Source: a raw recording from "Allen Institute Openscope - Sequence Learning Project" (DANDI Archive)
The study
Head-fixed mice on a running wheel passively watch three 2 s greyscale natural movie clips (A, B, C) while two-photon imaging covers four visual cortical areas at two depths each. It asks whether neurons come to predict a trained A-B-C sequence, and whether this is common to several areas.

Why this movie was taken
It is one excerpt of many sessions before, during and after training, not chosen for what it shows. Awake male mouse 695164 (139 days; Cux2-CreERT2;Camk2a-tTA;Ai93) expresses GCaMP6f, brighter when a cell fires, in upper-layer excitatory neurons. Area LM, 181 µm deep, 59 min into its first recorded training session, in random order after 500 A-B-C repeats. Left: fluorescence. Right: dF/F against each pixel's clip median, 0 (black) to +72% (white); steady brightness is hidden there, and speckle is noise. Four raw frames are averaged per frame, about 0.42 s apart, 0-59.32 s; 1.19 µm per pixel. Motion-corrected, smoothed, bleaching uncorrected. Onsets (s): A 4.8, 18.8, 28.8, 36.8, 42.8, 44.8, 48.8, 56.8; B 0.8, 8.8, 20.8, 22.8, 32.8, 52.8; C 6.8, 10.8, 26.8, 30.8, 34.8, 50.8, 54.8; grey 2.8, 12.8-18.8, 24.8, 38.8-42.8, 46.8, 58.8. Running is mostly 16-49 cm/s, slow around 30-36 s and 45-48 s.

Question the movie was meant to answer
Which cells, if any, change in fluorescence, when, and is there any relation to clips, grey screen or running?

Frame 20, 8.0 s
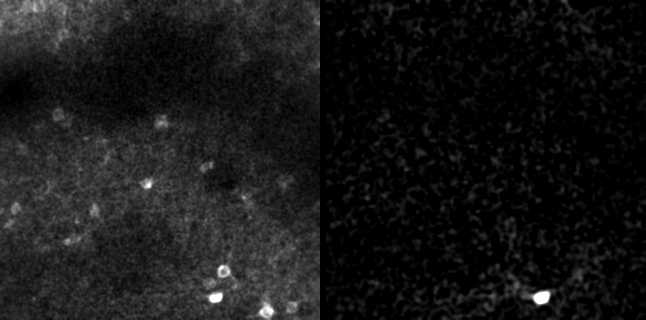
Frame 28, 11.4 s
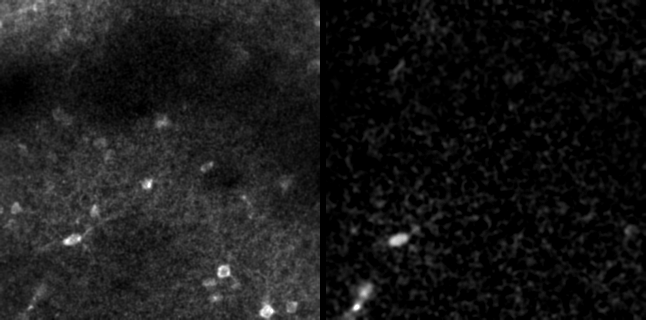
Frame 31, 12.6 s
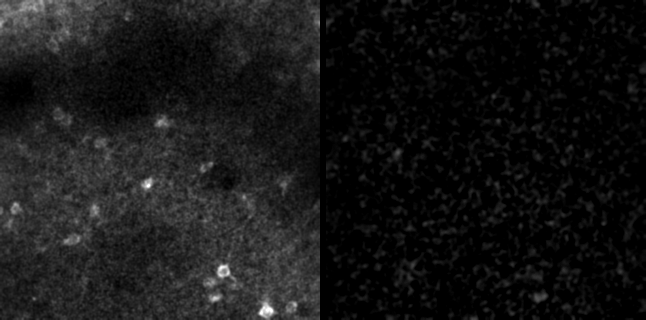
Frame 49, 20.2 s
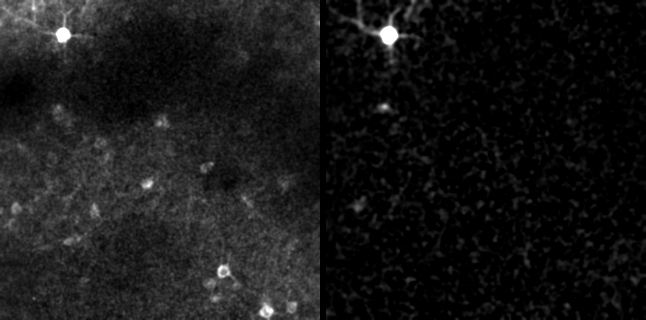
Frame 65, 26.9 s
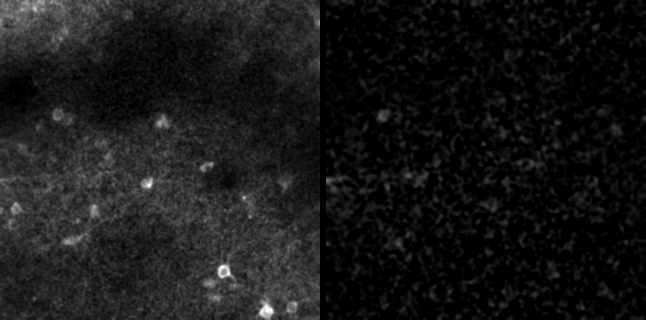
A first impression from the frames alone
The elongated C neuron's response size follows the interval since the previous C at least as well as running speed. C onsets are 4, 16, 4, 4, 16 and 4 s after the previous C onset (10.8 to 54.8 s). The two bursts that visibly fill the dendrites (27.3 and 51.3 s) are the two that follow 16 s gaps. The four responses after 4 s gaps are strong but nearly dendrite-free (11.4 s), faint (31.1 s), faint (35.3 s) and modest (55.1 s). The two faint ones coincide with slow running, but the 55.1 s response is modest without noted slow running. Stimulus-specific adaptation recovering over more than about 4 s is therefore a real rival to the running-gain account. The gap before the first C is unknown, and 11.4 s shows the rule is not strict.

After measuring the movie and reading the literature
One cell's response sizes versus repeat gap
A visual neuron that fires for one film clip gave its two largest of seven responses after 16-second gaps, but what is very probably the same cell showed no such rule three days earlier and other cells show no clear rule, so ordinary trial-to-trial variability is the likelier, though untested, explanation.

The test this claim needs, a regression over every C presentation of the session with running and pupil, cannot be run from a 60 s excerpt. What follows is weaker and points mostly, not wholly, against the claim.

In mouse LM an elongated upper-layer neuron responds to 7 of 7 C clips 0.3-0.6 s after onset and is nearly silent to the other 22 stimuli, apart from one 13-14% event of uncertain origin. Its peaks are 25, 42, 129, 9, 12, 50 and 20% dF/F, and the two C clips with 16 s gaps are the largest. Gap does rank the sizes better than running (0.80 against 0.46), and with running partialled out it reaches 0.90. That part of the observation stands.

Three parts do not. Only 1 burst fills the dendrites: 51.3 s and 11.4 s, after 16 and 4 s gaps, are alike. The C at 6.8 s, whose gap must be at least 10 s, is smaller than the next one, 4 s later; if its gap exceeded 16 s, rho drops to 0.60. A simple slow-or-running split explains as much log amplitude as gap.

The same LM field was filmed three days earlier with the mouse still. Registration, soma axis and dendrite directions all make the C-selective elongated cell there very probably the same one. Over 7 C trials the gap correlation is -0.31, and two 6 s gaps gave 103 and 26%. This shows no fixed gap rule and no need for running. It does not rule out an adaptation acquired in training, because the session preceded the A-B-C repeats; some pixels are clipped and the last trial is one frame.

Across movies, with duplicates merged and the target left out, 37 of 64 ROIs lean positive (mean 0.077, p 0.11), and 13 of 28 in still mice (mean 0.016), where a strong injected recovery would nearly always be seen. Against this, the unmerged set gave 52 of 81 and p 0.026, and one PM movie leans positive, so a weak general effect remains possible. For other C cells in the movie itself power is only 57%.

The best account is ordinary gain variability in one cell chosen for its pattern. Averaging into 0.42 s frames and clipping did not make the order, but so short an excerpt could. The nearest paper opened, PMC8397750, reports time-fixed movie responses with unstable gain in V1; PMC10724159 reports V1 adaptation that forgets stimuli older than 2 s. Nothing new remains beyond one LM example. Cause is untested.

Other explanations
1. Stimulus-specific adaptation recovering over more than 4 s (the finding's reading), specific to this session. About 12%. For: rho 0.80, partial 0.90; both 16 s gaps on top; unmerged population p 0.026. Against: C at 6.8 s (gap at least 10 s) is below C at 10.8 s (4 s); -0.31 in the earlier session; 5 of 9 other C ROIs positive in this movie, mean 0.059, p 0.36, with only 57% power for a strong effect. In mouse V1 gratings, stimuli beyond 2 s in the past are reported to have no influence (PMC10724159).

2. Running or arousal gain alone. About 8%. For: the two faintest of 7 (9, 12%) are the two with bin running 0 and 10 cm/s. Against: the largest came at 22 cm/s and the fastest bin gave 42%; the presumed same cell gave 26-112% with no running. Running is known only as 3 s means; pupil is missing.

3. Preceding stimulus. About 6%. For: the one giant response (1 of 7) is the only C after grey. Against: in the earlier session 2 C clips after grey gave 43 and 62%, inside the range after other clips. After B 42, 12, 20; after A 25, 9, 50: no rule.

4. A mixture of modest gap effect and running gain. About 4%. Compatible with partial rho 0.90, not estimable from 7 trials.

5. Artefact for the main pattern. About 2%. Clipping lowers the largest response; no whole-pixel drift; 1.4 s sums rank the same, so 0.42 s averaging did not create the order. The 60 s excerpt can create an apparent rule by chance; that belongs to the best explanation. The 46.7 s event may be a neighbour's dendrite, but its pattern matches the soma at r 0.79: unresolved.

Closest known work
Nearest: PMC8397750 (opened, passages read). Mouse V1 cells give brief, time-fixed episodes to a repeated natural movie clip, with high trial-to-trial variability and larger week-to-week gain changes. Same: brief time-locked response, unstable size. Differs: V1 not LM, one clip, no repeat-gap analysis seen in the passages read. Left as new: nothing beyond one LM example.
PMC10724159 (opened, passages read): fast adaptation in V1 gratings; stimuli beyond 2 s have no influence. Differs: gratings, V1, population.
PMC8967903 (opened, passages read): diverse running tuning in six visual areas including LM, natural movies included. Differs: no repeat gap in the passages read.
PMC10849505 (not opened, abstract only): sequence learning in V1 L2/3.
PMC11166327 (not opened, abstract only): slower recovery from repetition in human lateral and ventral occipitotemporal cortex than in V1-V3; different species and method.

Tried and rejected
- Not run, needed: regression over the whole random-order block with unclipped soma signal and pupil; only 60 s is available.
- Plain ROI amplitude at 27.3 s: clipped, replaced by template scaling.
- First registration call failed, redone by FFT.
- First population count (39 ROIs, mean rho 0.06, 21 positive): fixed 5-px clipped ROIs and no power check. Replaced by checks.
- A check (81 ROIs, p 0.026) counted neurites of one cell more than once: three C ROIs in the main movie had rho 0.84-0.89. Merged; the unfavourable value is kept above.
- 'Decisive' and 'within 1 px', in my first draft: withdrawn. The control is a different training state, and the offset is 1.5 px.
- Dendrite masks from frame 28 or 123: each favours its own frame, not used to rank them.
- Nearby soma at (43,245) in the earlier movie as another identity: no C response (maximum 10%), a check.
- Gap plus running regression on 7 trials: AICc worsens from 5.6 to 15-16.

